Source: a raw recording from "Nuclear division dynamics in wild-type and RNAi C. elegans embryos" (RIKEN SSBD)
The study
A collection of 3D time-lapse recordings of early C. elegans embryos, either wild type or with one gene silenced by RNAi, made to measure nuclear division dynamics.

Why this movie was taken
It is one of several untreated wild-type (N2) recordings in the collection, which can serve as a reference for the RNAi embryos. It was not selected for any particular event. Imaging is label-free DIC, so there is no fluorescent marker and contrast comes from optical differences within the embryo. The six panels are six focal planes of the same embryo, 3.5 µm apart, in reading order, not six embryos; a nucleus can pass from one panel to the next. Scale 0.158 µm per pixel. There are 180 frames, 40 s apart, from 0 to 119.3 min; time since fertilisation is not recorded, and anterior is not marked. Each frame was shrunk and divided by its median brightness, so overall brightness changes over time are not meaningful. 26 frames are missing and appear black; these are gaps in this copy, not biological events.

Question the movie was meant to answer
When and where do nuclei divide in an unperturbed early embryo, and how do their number, position and timing change during the recording?

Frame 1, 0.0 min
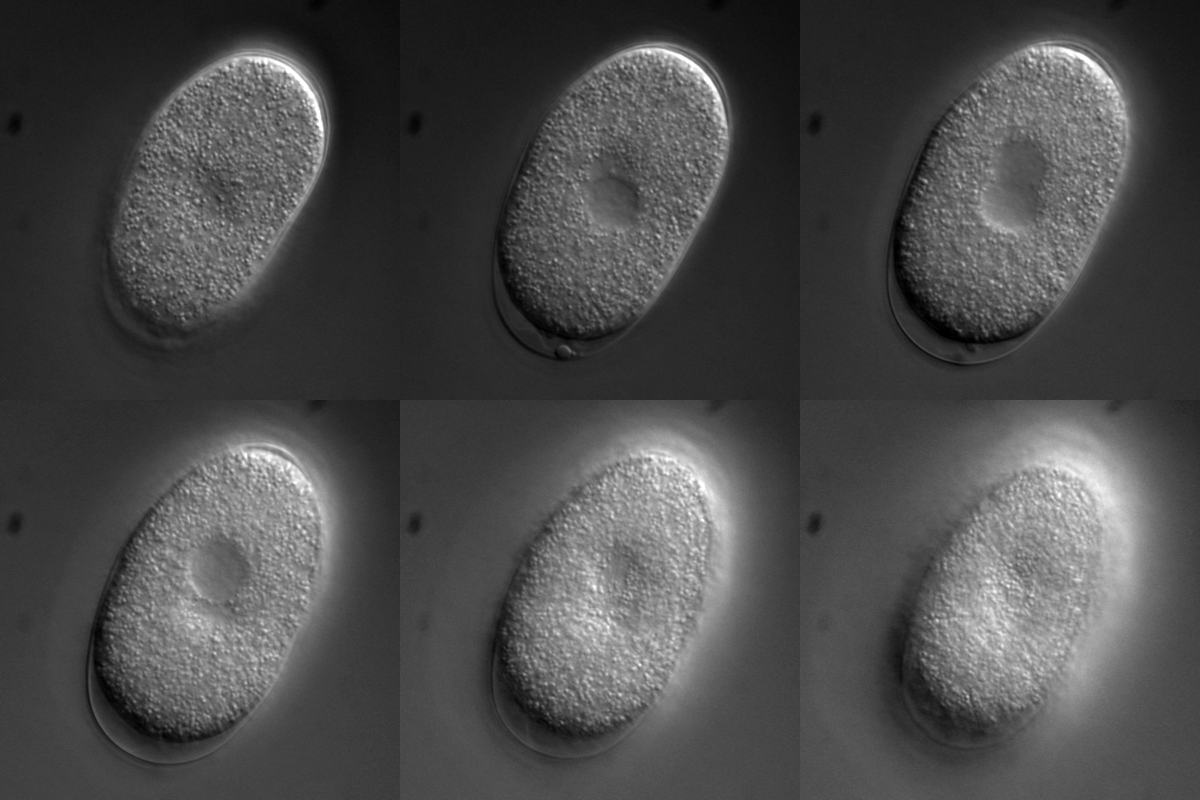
This is a one-cell *C. elegans* embryo: a single zygote inside an eggshell, its cytoplasm packed with yolk and lipid granules that give the grainy DIC texture. Nuclei exclude these granules and so appear as smooth discs. In this species, the egg and sperm pronuclei normally meet in the posterior half. Dynein pulling on microtubules from the sperm-derived centrosomes then brings the pair to the centre and turns it onto the long axis. PAR polarity makes cortical pulling stronger at the posterior, so the first spindle shifts that way and yields a larger AB and a smaller P1 cell, whose descendants divide on different clocks. The recording follows these divisions without perturbation, as a reference for RNAi embryos.

The zygote is now shortly before its first mitosis. Two smooth pronuclei lie together near mid-embryo, one sharpest in the second plane, the other in the fourth, and both overlapping in the third, so they are stacked partly in depth. Their intact outlines and central position suggest that meeting is over and centration is nearly complete, with no spindle or furrow yet. A small body in the gap at the lower end is probably a polar body, which tentatively marks that end as anterior; the first division's asymmetry should test this.

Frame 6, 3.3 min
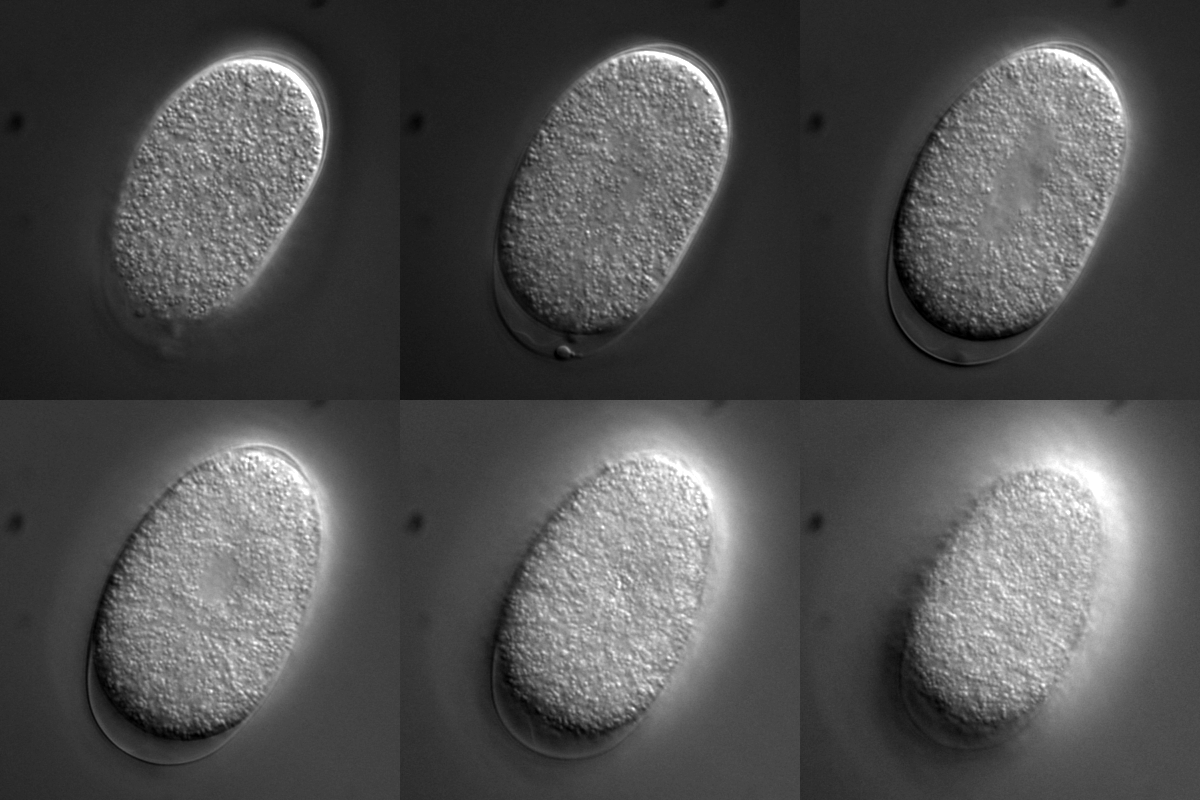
The zygote has entered its first mitosis. Up to 0.7 min both pronuclei keep crisp outlines, and the one in the fourth plane moves slightly toward the polar-body end, as expected if the pair is finishing centration from a posterior meeting point. That modestly supports calling the polar-body end anterior. The pronuclei then look smaller and less distinct at 1.3 min, and by 2.0 min no clear discs remain in any plane. This fits nuclear envelope breakdown, in which mitotic kinases dismantle nuclear pores and lamina so that spindle microtubules can reach both parental chromosome sets.

In their place, a faint granule-poor zone, elongated along the embryo's long axis, persists near mid-embryo at 3.3 min, clearest in the third plane. It is probably the assembling spindle, whose dense microtubules keep yolk out. Chromosomes are not resolved, so prometaphase or metaphase is only a guess. The spindle region is still roughly central, and no furrow has formed.

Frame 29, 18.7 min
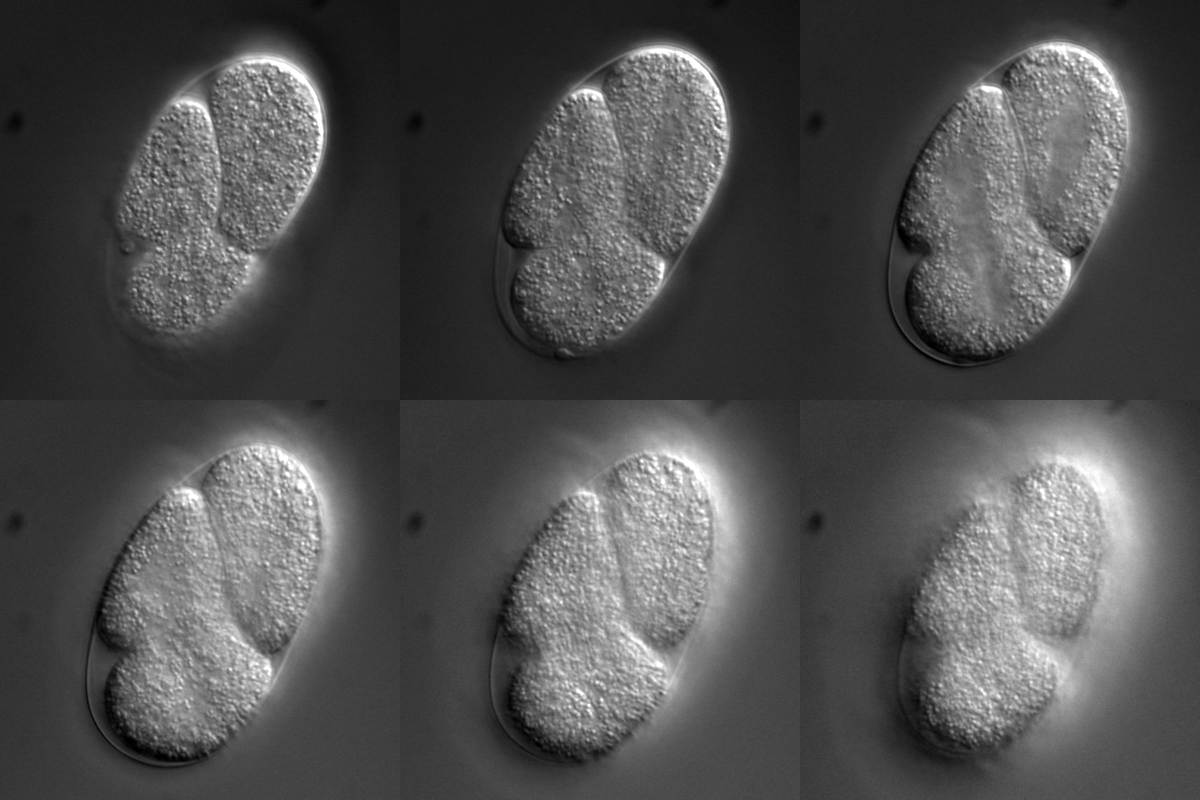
The embryo has finished its first asymmetric division and is now partway through the second round, with AB ahead of P1. A furrow bites in from one flank at 5.3 min, cuts most of the way across by 6.0 min and is complete by 7.3 min, when small nuclei are already re-forming close to the new boundary. They round up and move toward the cell centres by about 11 min. The larger cell lies at the polar-body end, supporting that end as anterior and the cell as AB.

AB enters mitosis first. Its nucleus is smooth at 15.3 min, shrunken at 16.7 min and gone at 17.3 min, replaced by an oblique clear zone, probably the spindle, while P1 still has its nucleus. At 18.7 min AB is in cytokinesis, with granule-poor cytoplasm running through the unclosed neck, and P1 holds an elongated clear zone along its long axis, probably its own spindle. In other work, PAR polarity enriches the mitotic kinase PLK-1 in AB (PMC7859328), while checkpoint signalling slows P1.

The posterior half of AB, the future ABp, extends alongside P1. The confining eggshell probably pushes the elongating AB past P1, producing this skewed arrangement.

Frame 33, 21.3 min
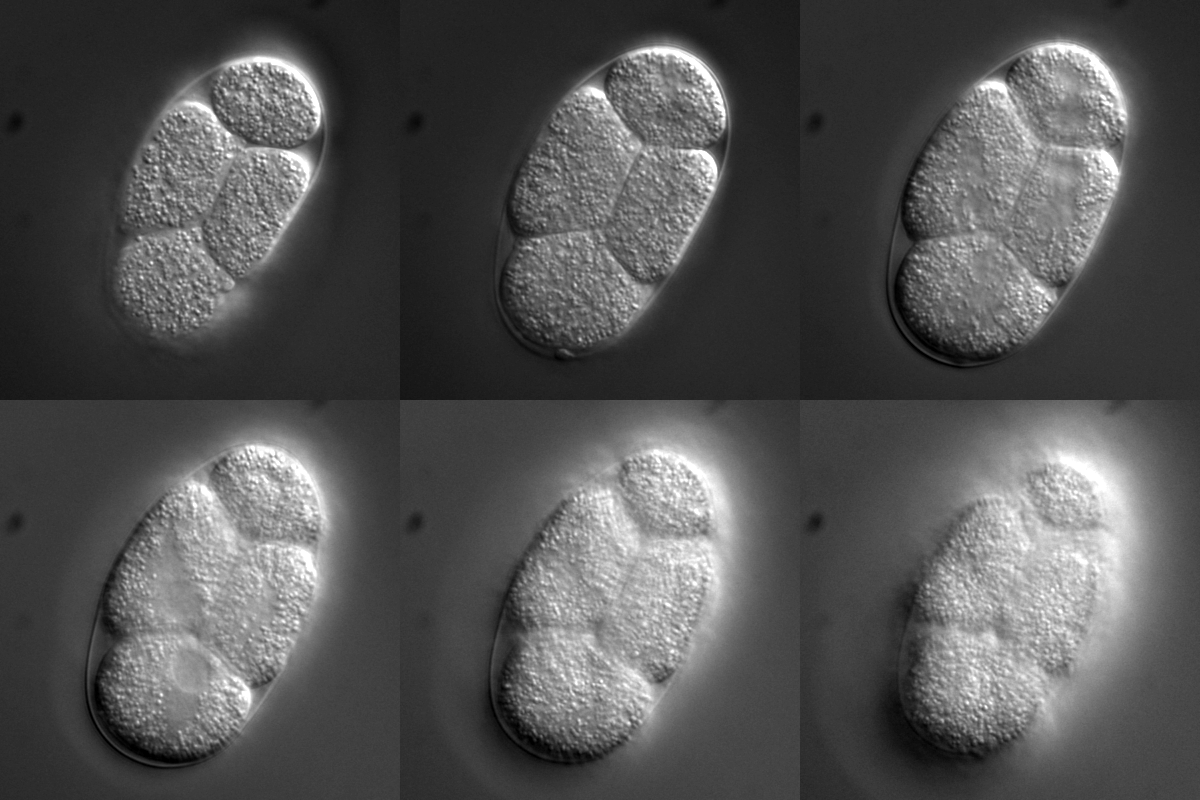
The embryo completes its second round and becomes four cells, with P1 dividing about 2 min after AB. AB's actomyosin ring closes off the neck first: the ABa-ABp boundary crosses the upper planes by 19.3 min and the fourth by 20.7 min. P1's clear zone is stretched along its long axis at 20.0 min, consistent with anaphase and supporting the earlier spindle reading. A furrow then cuts rapidly, still open in the third plane at 20.7 min but crossing every plane by 21.3 min. The posterior daughter, P2, is smaller than EMS, as expected from PAR-dependent spindle displacement.

The cells now form a rhombus: ABa anterior, P2 posterior, with ABp and EMS between them, marking the future dorsal and ventral sides. ABp touches P2 but ABa does not; in other work, this contact lets P2's Delta-like APX-1 activate Notch in ABp alone. ABa has re-formed a round nucleus in the fourth plane, while P2 and EMS show only vague clear areas, probably because they left mitosis later.

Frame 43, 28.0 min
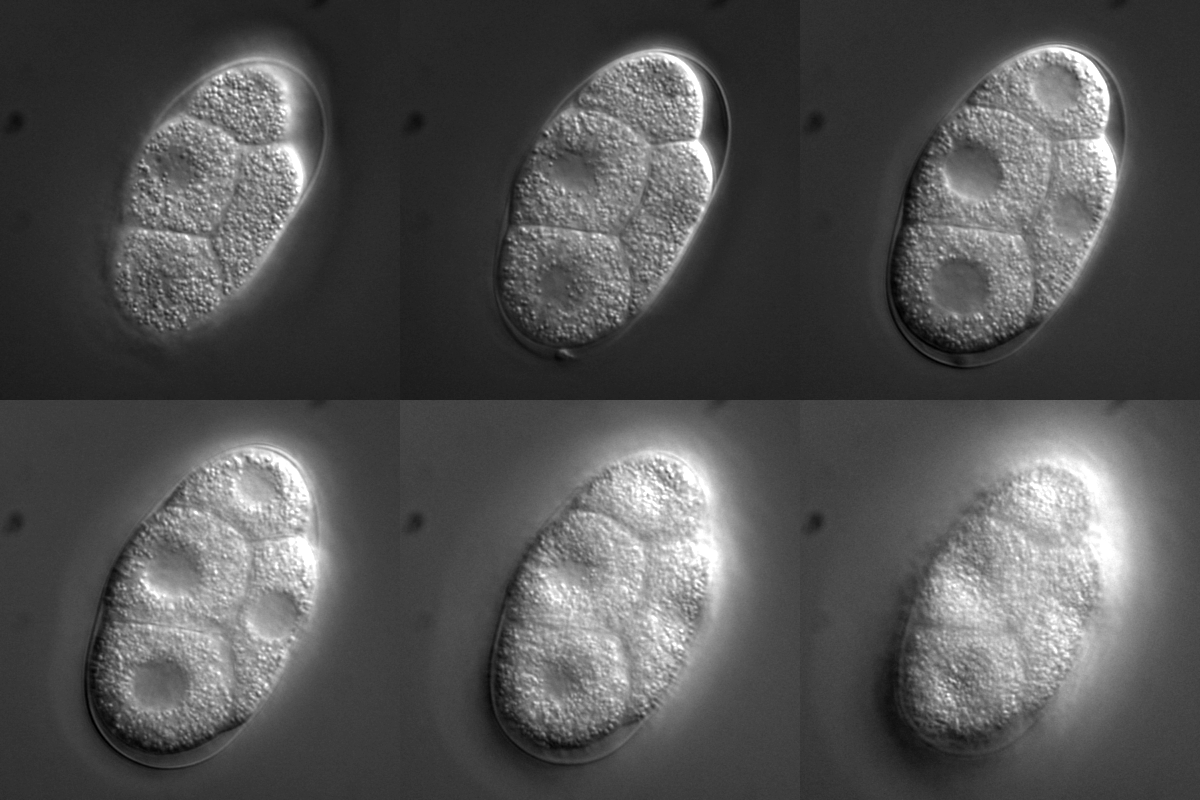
The four-cell embryo is in interphase, rebuilding and enlarging its nuclei before the third round of division. ABa already had a nucleus. ABp's becomes distinct by about 23.3 min, and those of EMS and P2 by 24.7–26.0 min, matching the AB lead at the previous division. By 28.0 min all four cells hold smooth nuclei, and no new furrow has formed. Nuclear import through re-formed pores probably drives this swelling. In other work, early cycles lack clear gap phases, so DNA replication likely occurs now. The larger ABa and ABp nuclei fit both their head start and their greater cytoplasmic volume. ABa's nucleus has also moved from near the new ABp boundary toward the cell centre, probably through microtubule-based centring.

The cells also press together: P2 spreads along ABp, and ABa and EMS share a longer boundary, while fluid space opens beside P2 and EMS under the eggshell. Relaxation after cytokinesis and cadherin adhesion probably contribute. The P2–ABp contact needed for Notch signalling persists and broadens.

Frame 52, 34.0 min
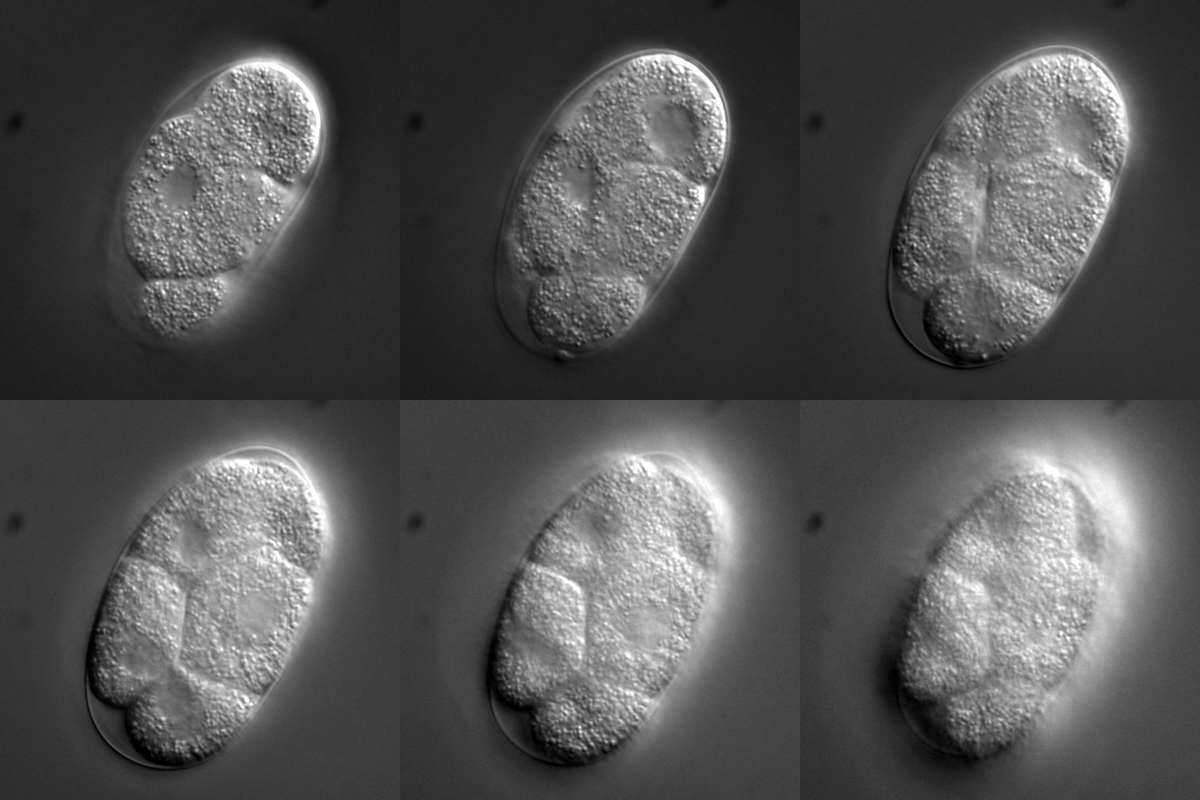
Both AB cells divide almost synchronously, taking the embryo from four cells to six while P2 remains in interphase. Their nuclei lose crisp outlines by 29.3 min. At 30.7 min each AB cell has a compact granule-poor spot recurring through several planes, fitting a spindle seen nearly end-on. Only 80 s later the cells are being partitioned, and by 34.0 min ABp's two daughter nuclei lie in the first and fifth planes.

These divisions therefore run largely through the depth, along the future left-right axis. In both pairs the shallower daughter lies more anteriorly, with ABa's filling the anterior pole. This matches the known skew placing ABal and ABpl ahead of ABar and ABpr, so the shallow side is probably left. In other work, chiral actomyosin flows drive the skew, setting left-right asymmetry.

EMS still has a sharp nucleus at 32.0 min but only a diffuse clear zone at 34.0 min, probably mitotic entry. P2's intact nucleus confirms that it lags.

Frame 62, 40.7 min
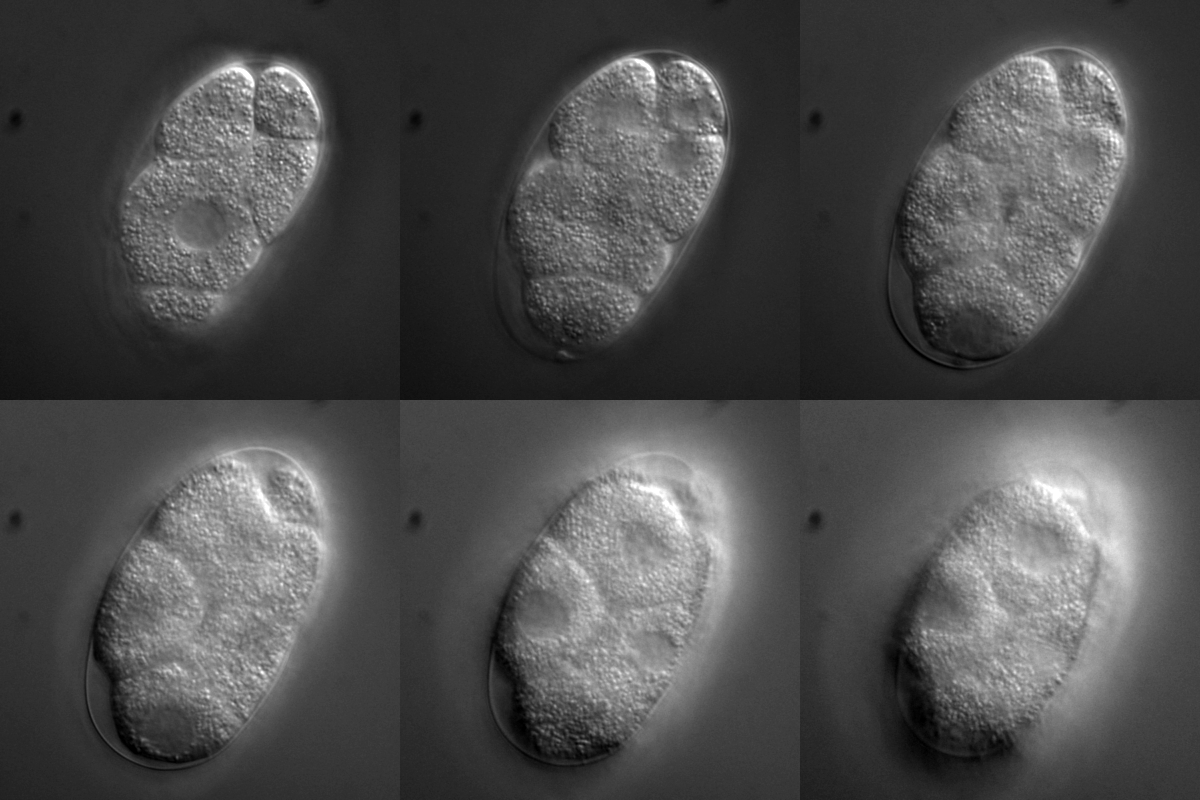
The founder cells complete the third round of division, taking the embryo from six cells to eight in the order AB, EMS, P2. EMS cleaves between 34.0 and 36.0 min, confirming its mitotic entry. By 37.3 min its daughters have nuclei: E beside P2, MS more anterior and deeper. In other work, P2's Wnt and Src signals orient this spindle and make the contacting daughter gut-forming E.

P2 still has a nucleus at 36.0 min, then a broad clear zone at 37.3 min, probably its spindle. A notch indents the posterior surface at 38.7 min, and by 40.7 min a boundary separates two daughters. The smaller, ventral one beside E is probably P3, the germline precursor; the larger, dorsal one is C. This fits the known reversal of P2 polarity, which places P3 next to E.

Meanwhile, the four AB granddaughters stay in interphase with enlarging nuclei, and ABpr's shifts posteriorly.

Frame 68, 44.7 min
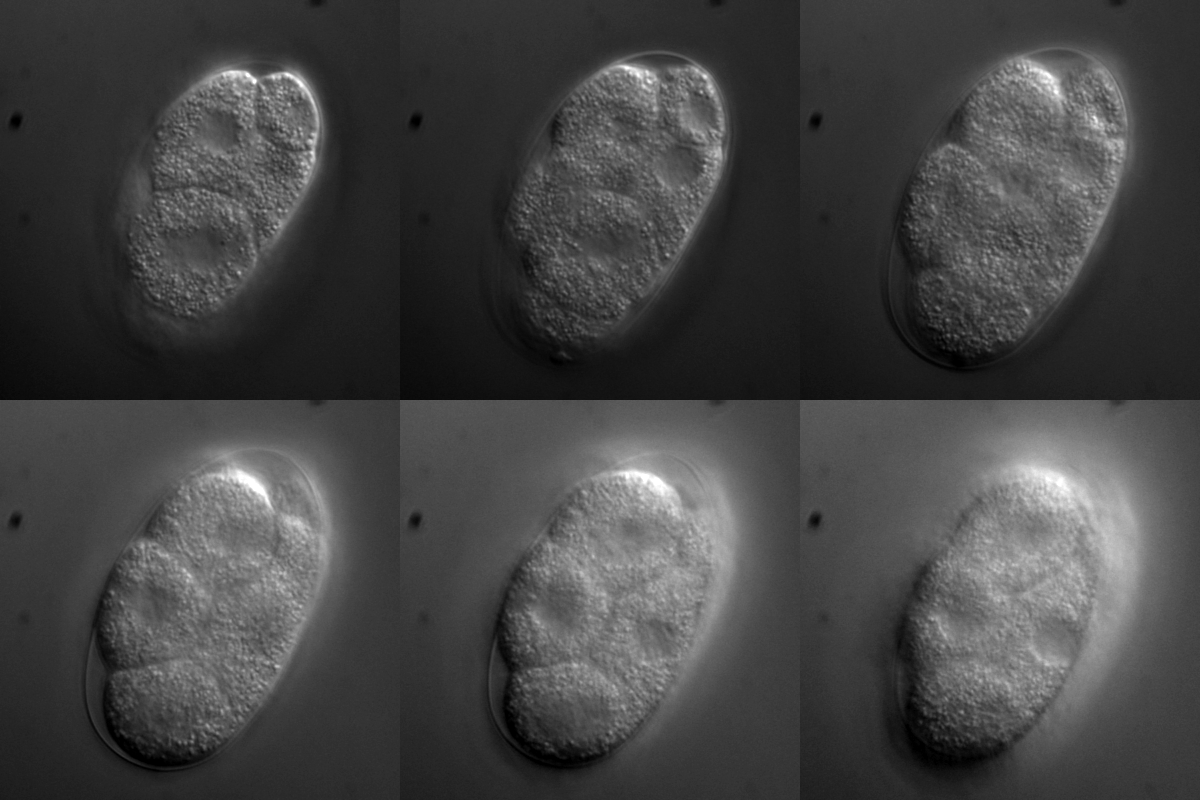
The four AB granddaughters are entering mitosis nearly together, while the embryo remains at eight cells. Their nuclei are still well outlined at 42.0 min, but edges soften by 43.3–44.0 min. By 44.7 min ABpl, ABal, ABar and ABpr hold mostly diffuse granule-poor zones. This fits envelope breakdown and early spindle assembly, although chromosomes are unresolved and no furrow is visible. ABpl and ABal also have more rounded borders, probably from mitotic cortical tension.

E, MS, C and P3 stay in interphase, with nuclei still recognisable at 44.7 min; C's becomes distinct in the first plane from about 42.7 min. They were born later, and other work also shows longer cycles in these lineages, so the AB lead persists.

The cells also rearrange: ABal leaves the shallowest plane and its nucleus is clearest deeper, while ABpl extends anteriorly over it. This resembles the known anterior movement of ABpl, though slight tilting of the embryo could contribute.

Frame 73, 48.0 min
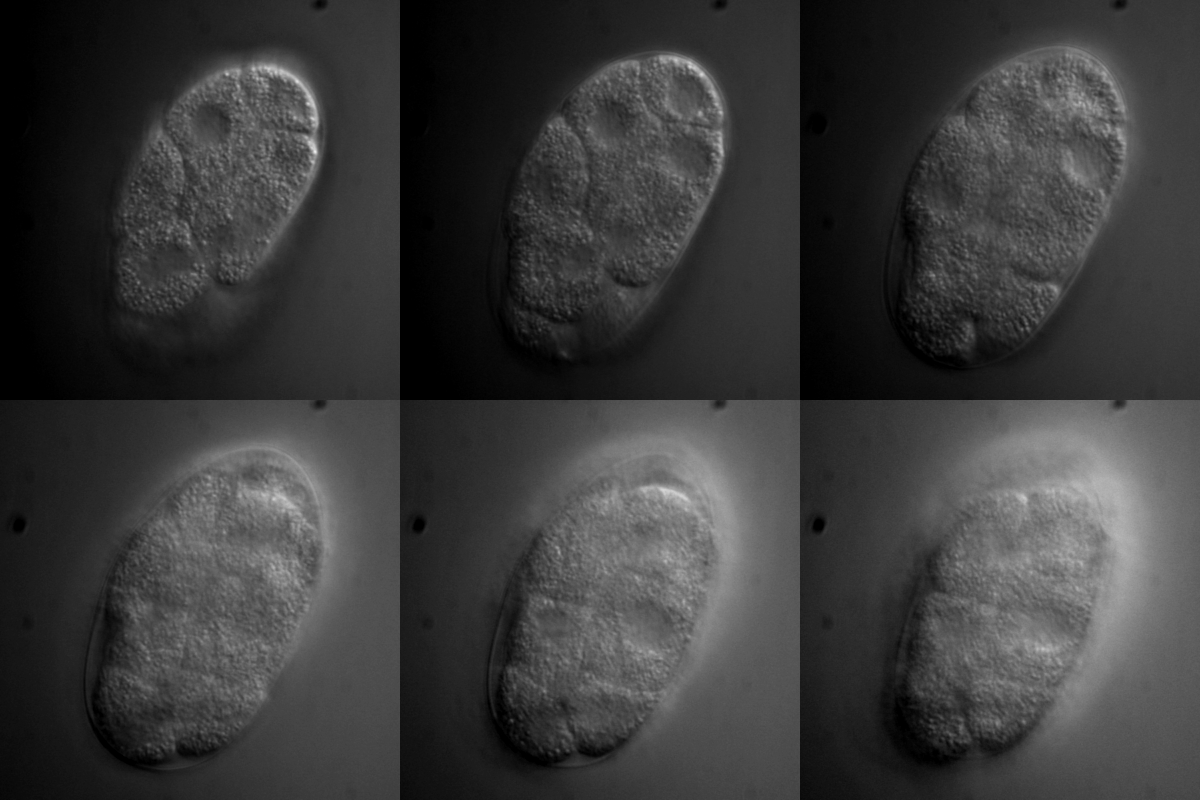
The four AB granddaughters divide almost synchronously, taking the embryo from eight cells to about twelve. ABpl's clear zone stretches across the embryo at 45.3–46.0 min, consistent with a spindle moving into anaphase. By 47.3 min a cleft separates its two daughters in the shallow planes. A notch also cuts ABal at the anterior pole from 46.7 min, and ABpr shows paired clear patches and then a posterior indentation in the deepest plane.

These three spindles appear roughly parallel. ABar differs: one probable daughter rises into the shallow planes beside C by 46.7–47.3 min, while the other stays deeper, where a nucleus is visible at 48.0 min. This fits the known perpendicular ABar spindle, which in other work is oriented by Wnt signalling, including from C.

C and P3 keep distinct interphase nuclei, so the AB lead persists. E and MS are still uncleaved, but their nuclei look softer, from either a focal shift or approaching mitosis.

